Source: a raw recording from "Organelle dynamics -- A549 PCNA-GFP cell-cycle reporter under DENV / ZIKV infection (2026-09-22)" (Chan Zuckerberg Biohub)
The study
A549 human lung adenocarcinoma cells (ATCC CCL-185), endogenously tagged with PCNA-GFP, were left uninfected (well C2) or infected at MOI 5 with dengue virus (C3) or Zika virus (C4), with 28 fields per condition. Cells were seeded at 70,000 per well and imaged live in 3D on the mantis label-free and light-sheet microscope.

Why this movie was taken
It is one of the dengue fields (well C3) in a collection made to follow organelle and cell-cycle behaviour under infection, and was not chosen for what it shows. Left panel: fluorescence, white = PCNA, a reporter of S-phase DNA replication foci. Right panel: label-free phase of the same field, one plane. No channel reports which cells are infected. 91 frames, 30 min apart, from 3 h to 48 h after infection; virus was added before filming began. 0.227 µm per pixel. Fluorescence is a projection that may not span the cells' whole depth, reduced in size, at fixed contrast with gamma 0.55; the brightest parts can saturate. Bleaching, drift and focus are not corrected. Fields of one well may overlap, so they are not independent replicates.

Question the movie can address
Do PCNA signal, cell shape, division and cell number change between 3 h and 48 h after addition of dengue virus, and if so when and in which cells?

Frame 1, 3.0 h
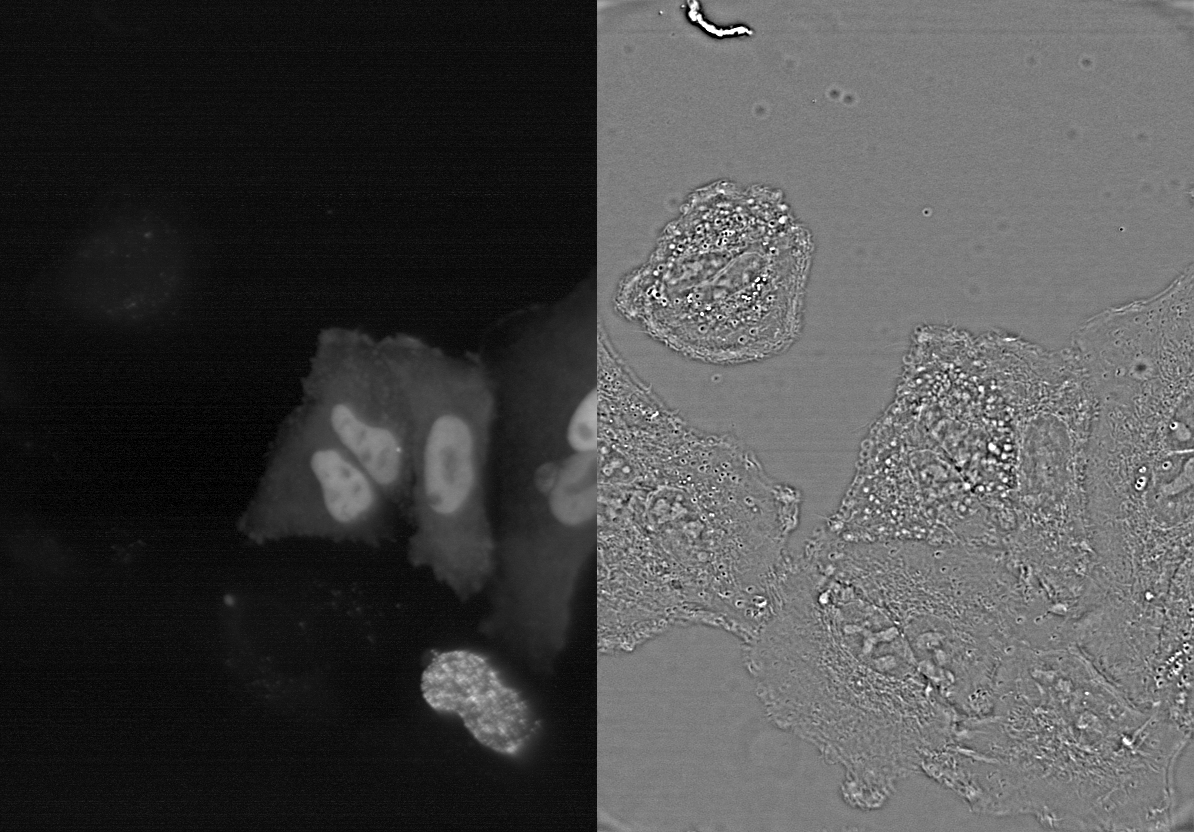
PCNA is the sliding clamp that rings DNA and tethers polymerases at replication forks. In G1 and G2 it is mostly diffuse in the nucleus; in S phase it gathers into replication foci, whose pattern changes as early- and then late-replicating DNA is copied. Dengue virus instead replicates its RNA in the cytoplasm, on remodelled ER membranes. The experiment asks whether infection alters this cycle, cell shape or survival.

At 3 h, these A549 cells are unsynchronised, spread and attached: most touch one another, and one granule-rich island, of one or more cells, stands apart. The lowest labelled nucleus is in S phase: bright PCNA foci pack its interior. The central nuclei hold smooth PCNA that spares the nucleoli, so they are outside S phase, though G1 and G2 cannot be told apart. Two of them lie side by side in one granule-rich patch, as two close neighbours or one binucleate cell would, and the cell at the edge may also have several nuclei. The island and the large flat cells have intact bodies but almost no nuclear PCNA, probably because they lack the tag or express little; their cycle cannot be read.

In other work, dengue at this stage is entering and beginning translation, with progeny hours away. The vesicles here cannot be assigned to infection, and no cell is visibly dying or dividing.

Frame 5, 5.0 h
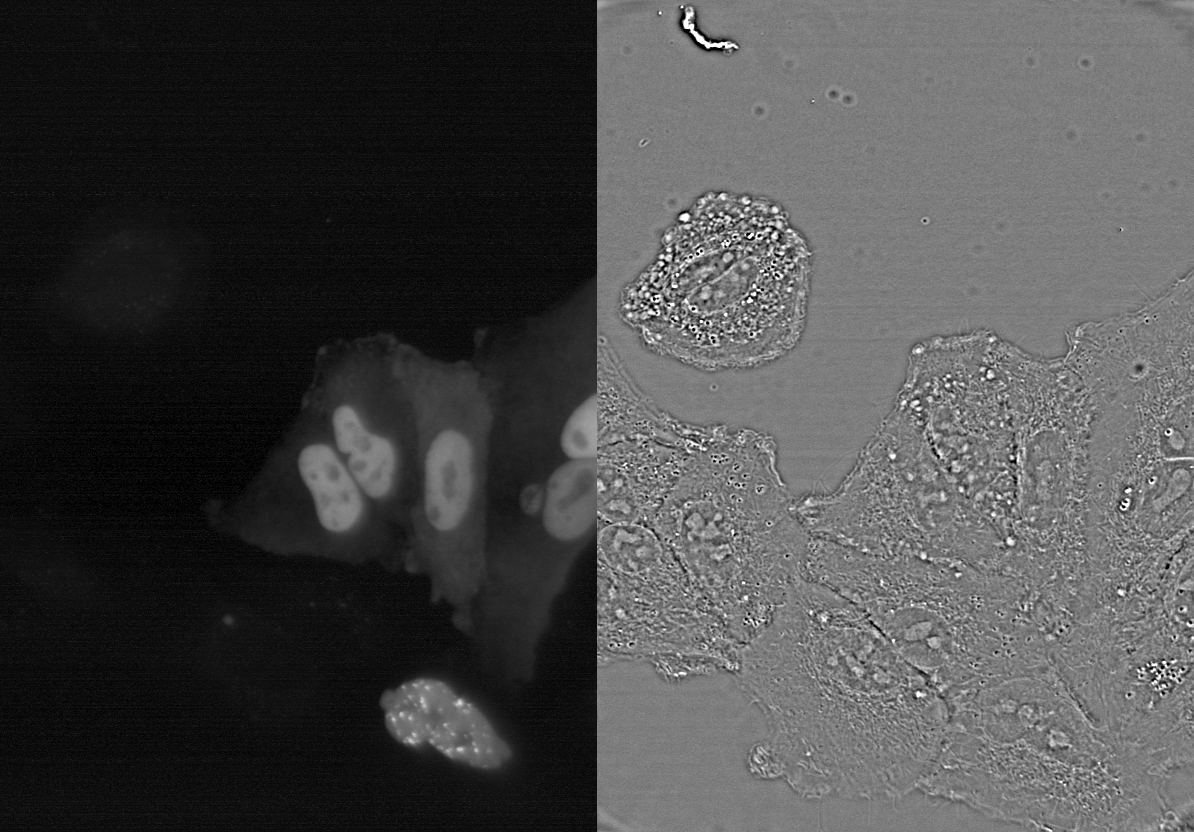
The replicating cell is moving from bulk genome copying into late S phase. Its PCNA foci coarsen somewhat until 4.5 h; by 5 h the dense field has become a few dozen bright spots on a smooth nuclear background. Known S-phase patterns suggest that most forks have finished and released their clamps into the nucleoplasm, leaving clusters in late-replicating heterochromatin. Defocus alone would not leave sharp foci above diffuse PCNA. So DNA synthesis is still progressing in this cell, though its infection status is unknown.

The central nuclei form no foci, so none has entered S phase. The two paired nuclei belong to cytoplasm that spreads and extends a pointed protrusion; by 4 h it and its flat neighbours have closed the gap between them. Its PCNA dims, probably as it thins. Its granules become less conspicuous, through flattening, redistribution or the single focal plane. The edge cell keeps a small PCNA-filled body beside its nucleus, likely a micronucleus or nuclear bleb already present at 3 h. No cell divides or dies.

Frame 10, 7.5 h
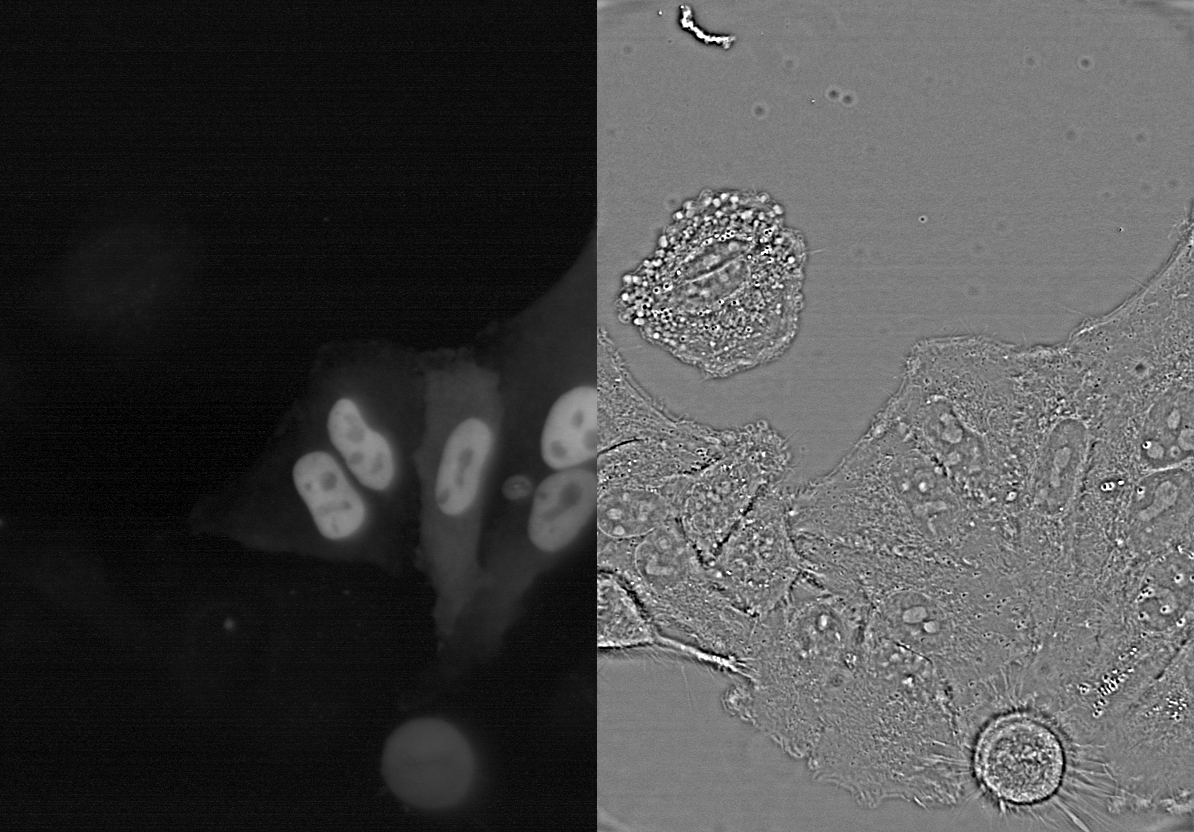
Three cells reach mitosis in this interval, so early exposure to dengue virus has not stopped cycling in this field. The late-S cell loses its last PCNA foci by 5.5 h, as its remaining forks finish and unload their clamps. It holds smooth nuclear PCNA through 7 h, a G2 of about two hours. By 7.5 h it has rounded on retraction fibres, and its PCNA fills the whole cell more dimly: the nuclear envelope has broken down and the nuclear pool is diluted into the cytoplasm. A faint darker band may be chromosomes excluding PCNA.

Two barely labelled cells show that low PCNA-GFP does not mean arrest. One flat cell rounds at 5.5 h, becomes two ruffling daughters by 6 h and has respread by 6.5 h. A cell in the left-hand group rounds with a visible chromosome plate at 7 h and is two daughters at 7.5 h.

The central nuclei still form no foci. The edge cell's small body now lies clear of its nucleus, favouring a micronucleus. Infection status remains unknown.

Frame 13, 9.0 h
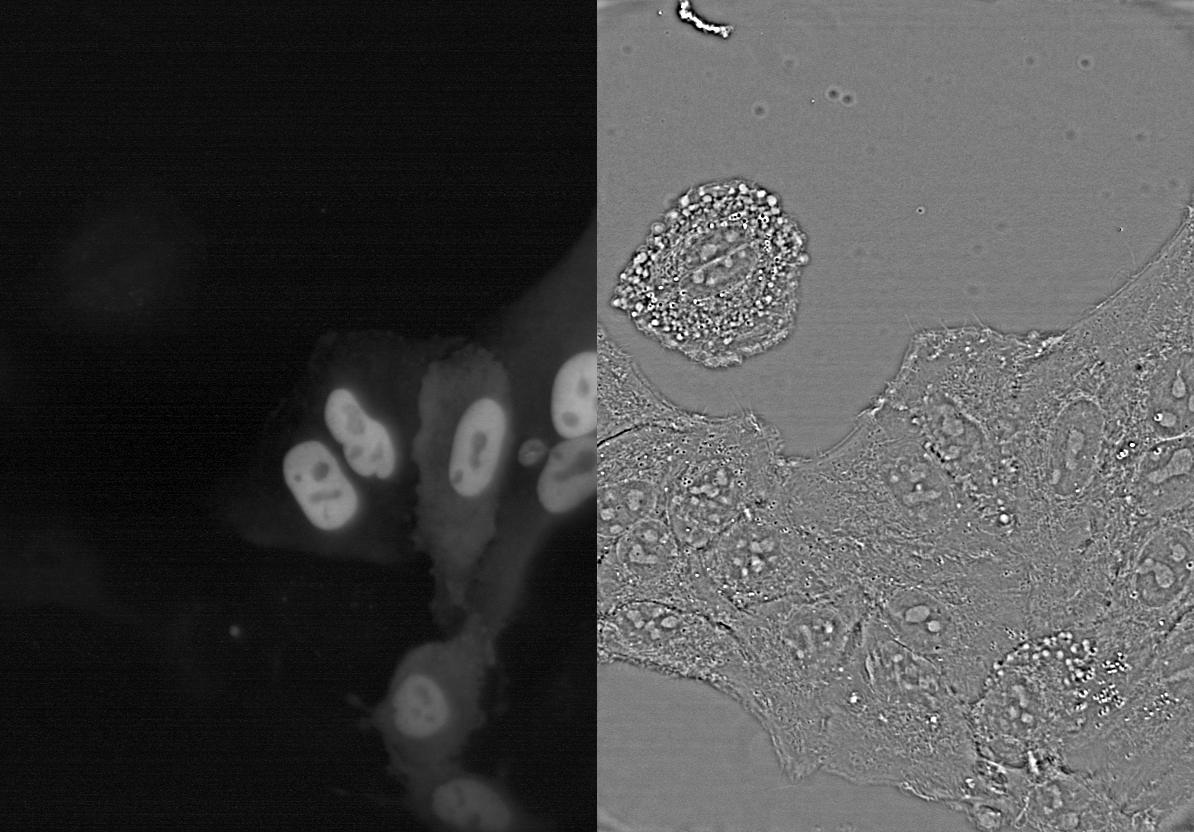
The late-replicating cell completes division and its daughters rebuild their nuclei, so this cell has now been followed from S phase through G2 and mitosis into early G1. By 8 h it is two blebbing daughters with PCNA still throughout their cytoplasm. Blebbing at mitotic exit is usually cortical contractility settling as adhesion returns; subsequent spreading argues against apoptosis. By 8.5 h PCNA is concentrated in both nuclei, and by 9 h dark nucleolus-like gaps are clearer. The re-formed envelope is evidently importing PCNA, although much remains cytoplasmic. No foci appear, as expected before S phase.

The earlier daughters in the left-hand group also flatten, and their nuclei show several distinct nucleoli by 8.5–9 h, consistent with rRNA transcription resuming. A thick, contracted cell at the margin respreads too, but its prior division is not visible.

The central nuclei still lack foci, and the micronucleus-like body persists. No cell dies. These divisions show preserved cycling, not absence of infection.

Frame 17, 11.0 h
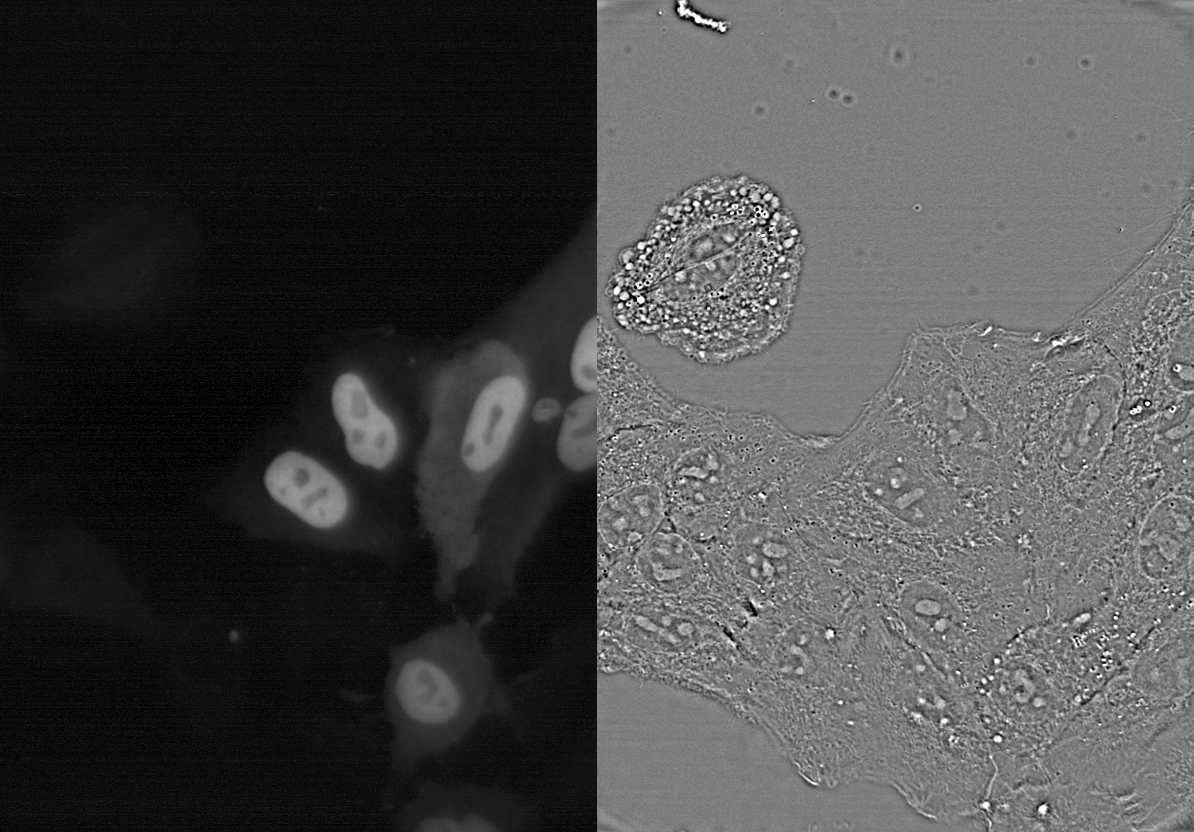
The cell that divided around 8 h is settling into G1. Its visible daughter flattens: the nucleus enlarges modestly and stands out more from the cytoplasm, consistent with continued PCNA import and cell thinning, although much PCNA remains cytoplasmic. Its separate PCNA-poor nucleolar gaps become a larger curved gap by 11 h. This probably reflects nucleoli fusing as ribosome production resumes, though nuclear rotation could contribute. The crowded granules around this nucleus become sparser as the cell spreads, so they look more like temporary post-mitotic packing than a lasting infection effect. Its sister moves largely out of view.

The central nuclei stay smooth, without S-phase foci. Eight hours without replication is compatible with a long G1 or quiescence, or with G2, and need not mean viral arrest. The two paired nuclei drift from about 15 to 20 µm apart, which favours two adjoining cells over one binucleate cell without settling it.

The micronucleus-like body persists, and no new division or death is visible. Dengue RNA replication could be under way by now, but nothing here reports it.

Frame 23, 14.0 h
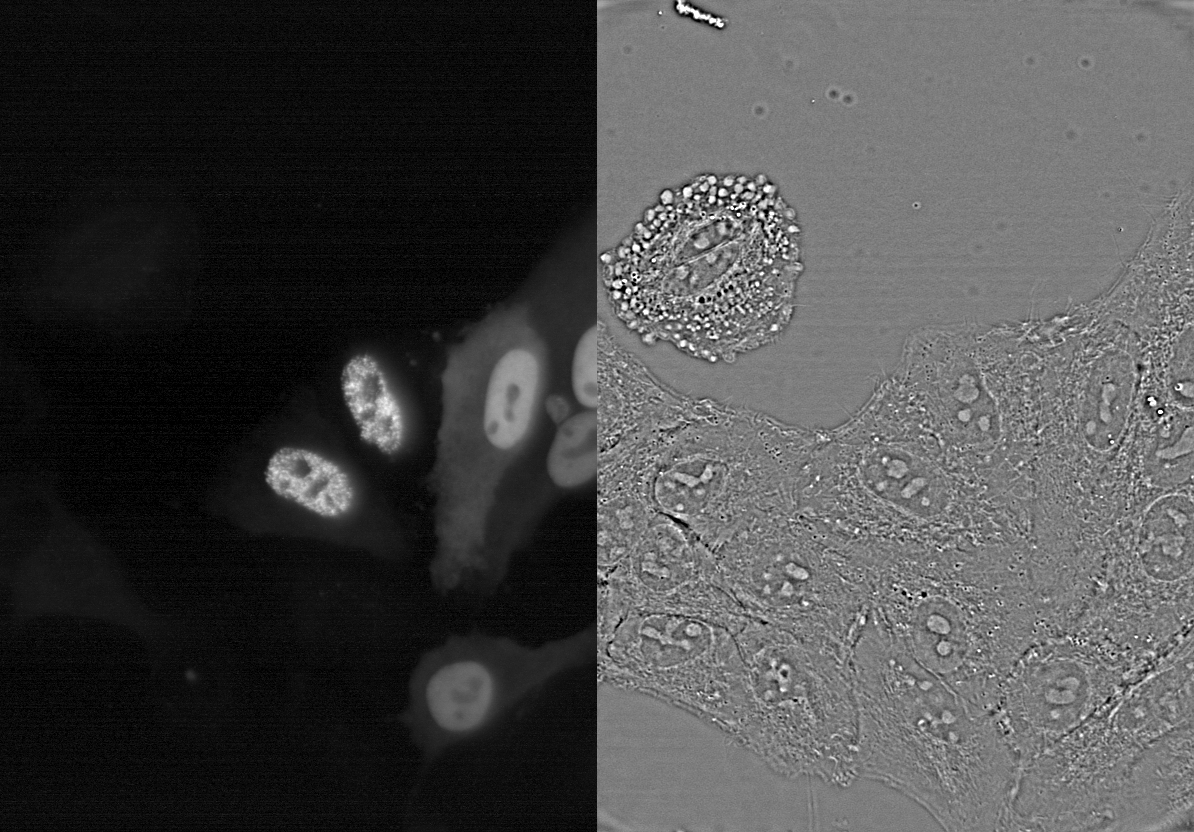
The two paired central nuclei enter S phase, so at least 9 h of smooth PCNA was most likely G1 or quiescence, not G2. The nucleus farther from the PCNA-rich elongated cell turns from smooth to densely speckled between 12 and 12.5 h. Its partner shows faint foci at 13 h and strong ones by 13.5 h. PCNA is being loaded onto newly fired forks throughout the nucleus outside the nucleoli, as in early S. Such widespread, persistent foci fit replication better than local DNA repair.

The cytoplasm around the farther nucleus keeps its PCNA, while the zone around its partner dims to roughly half that level by 14–14.5 h. One shared cytoplasm should be uniform, so these are more likely two adjoining cells, and the lag of 0.5–1 h would fit sisters. The elongated neighbour and edge nuclei remain smooth.

The daughter from the 8 h division also stays focus-free, as expected in G1, while extending a long process and moving. No division or death is visible. Dengue exposure has therefore not blocked S-phase entry here by 14 h, though these cells may be uninfected.

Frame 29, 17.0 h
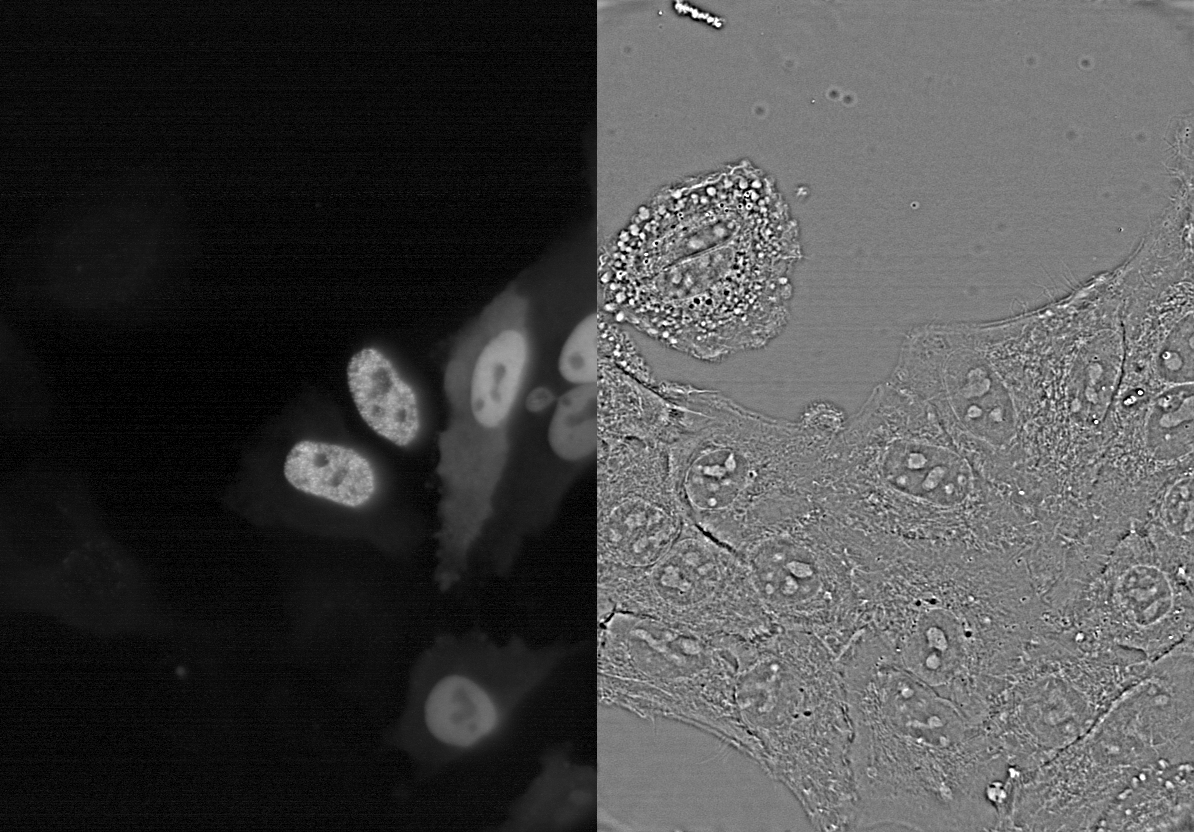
The two paired nuclei advance through early-to-mid S phase: PCNA stays loaded throughout both, but the uneven bright clusters of 14 h give way to finer, more even speckling around the nucleoli by 16–17 h. Both nuclei also broaden, consistent with growth as DNA accumulates. Neither shows the sparse coarse foci of late S, so replication is continuing rather than finishing, with no obvious sign of a stall.

A barely labelled cell at the edge rounds up by 15.5 h, then flattens over the next hour. Two nuclei lie in that area by 17 h, so it probably divided, although separation is not clearly resolved. A PCNA-bearing cell comes into view at the lower margin at 16.5 h as a ragged body without a distinct nucleus, and a faint nucleus emerges by 17 h; it is probably a fresh daughter of a division outside the field. Faint puncta over a weakly labelled nucleus in the left-hand group at 17 h may be replication foci.

The followed daughter from the 8 h division remains focus-free, giving a G1 of at least 9 h so far. The isolated island shows two nuclei on either side of an internal boundary, so it is probably two cells, and it extends a thin lamella. No death is visible, and infection status remains unknown.

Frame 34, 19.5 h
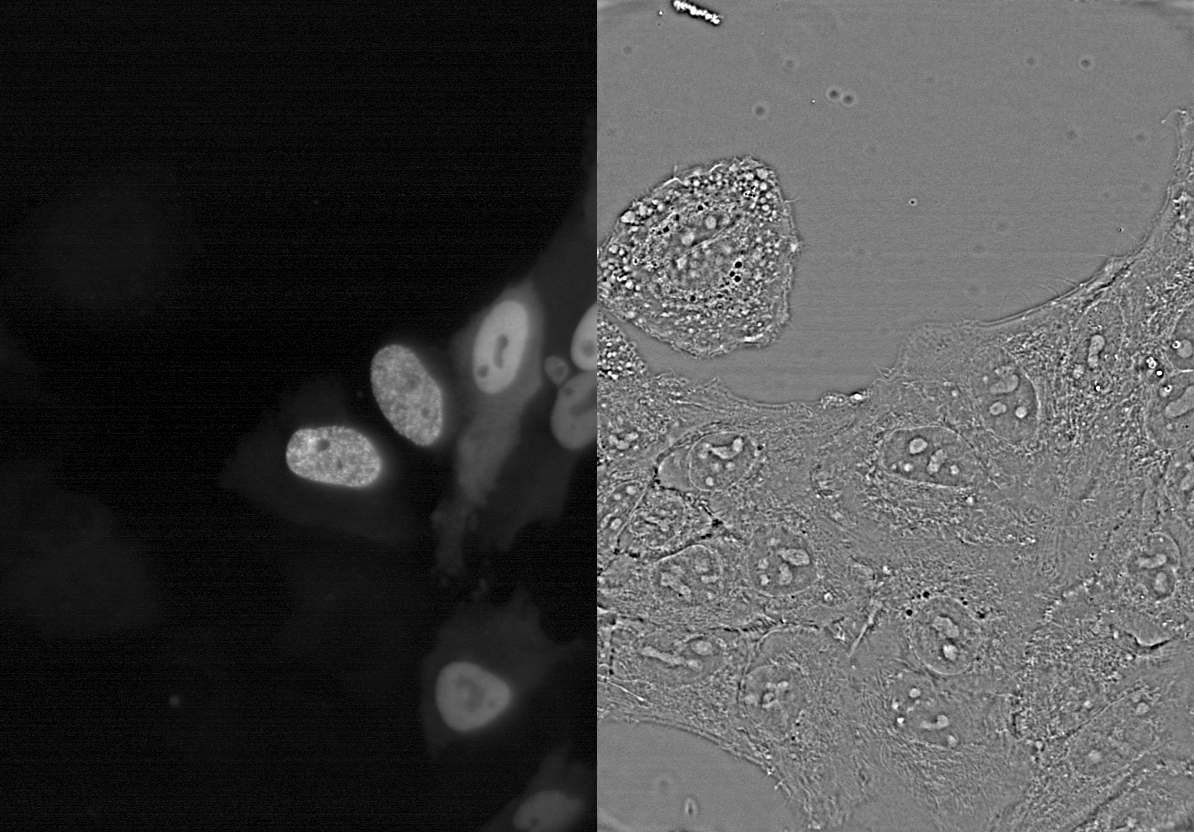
The two paired nuclei are still replicating 6.5–7 h after foci first appeared, and S phase is nearing its end. The even speckling at 17 h becomes patchier in the lower nucleus, with brighter PCNA patches near a nucleolus and the nuclear edge, places where later-replicating DNA tends to lie. The upper nucleus loses contrast between 19 and 19.5 h, so its forks are probably finishing and releasing PCNA first, though focus could contribute. In HeLa cells S phase averages about 7.2 h (PMC3447815), so this is an ordinary length with no sign of a stall. Neither nucleus shows sparse coarse late foci.

In the left-hand group, an almost unlabelled cell rounds at 17.5 h, pulling off its surroundings and leaving fibre-like strands. It is contracted and ruffling at 18 h and flattened by 18.5 h, and small neighbouring nuclei lie there by 19.5 h, so it very likely divided. The faint puncta in the adjoining nucleus at 17 h do not persist, which fits either the last replication foci finishing or a passing signal.

The followed daughter stays focus-free, extending G1 to about 11 h. The elongated cell's nucleus is also smooth. No death is visible, so cycling continues at 19.5 h.

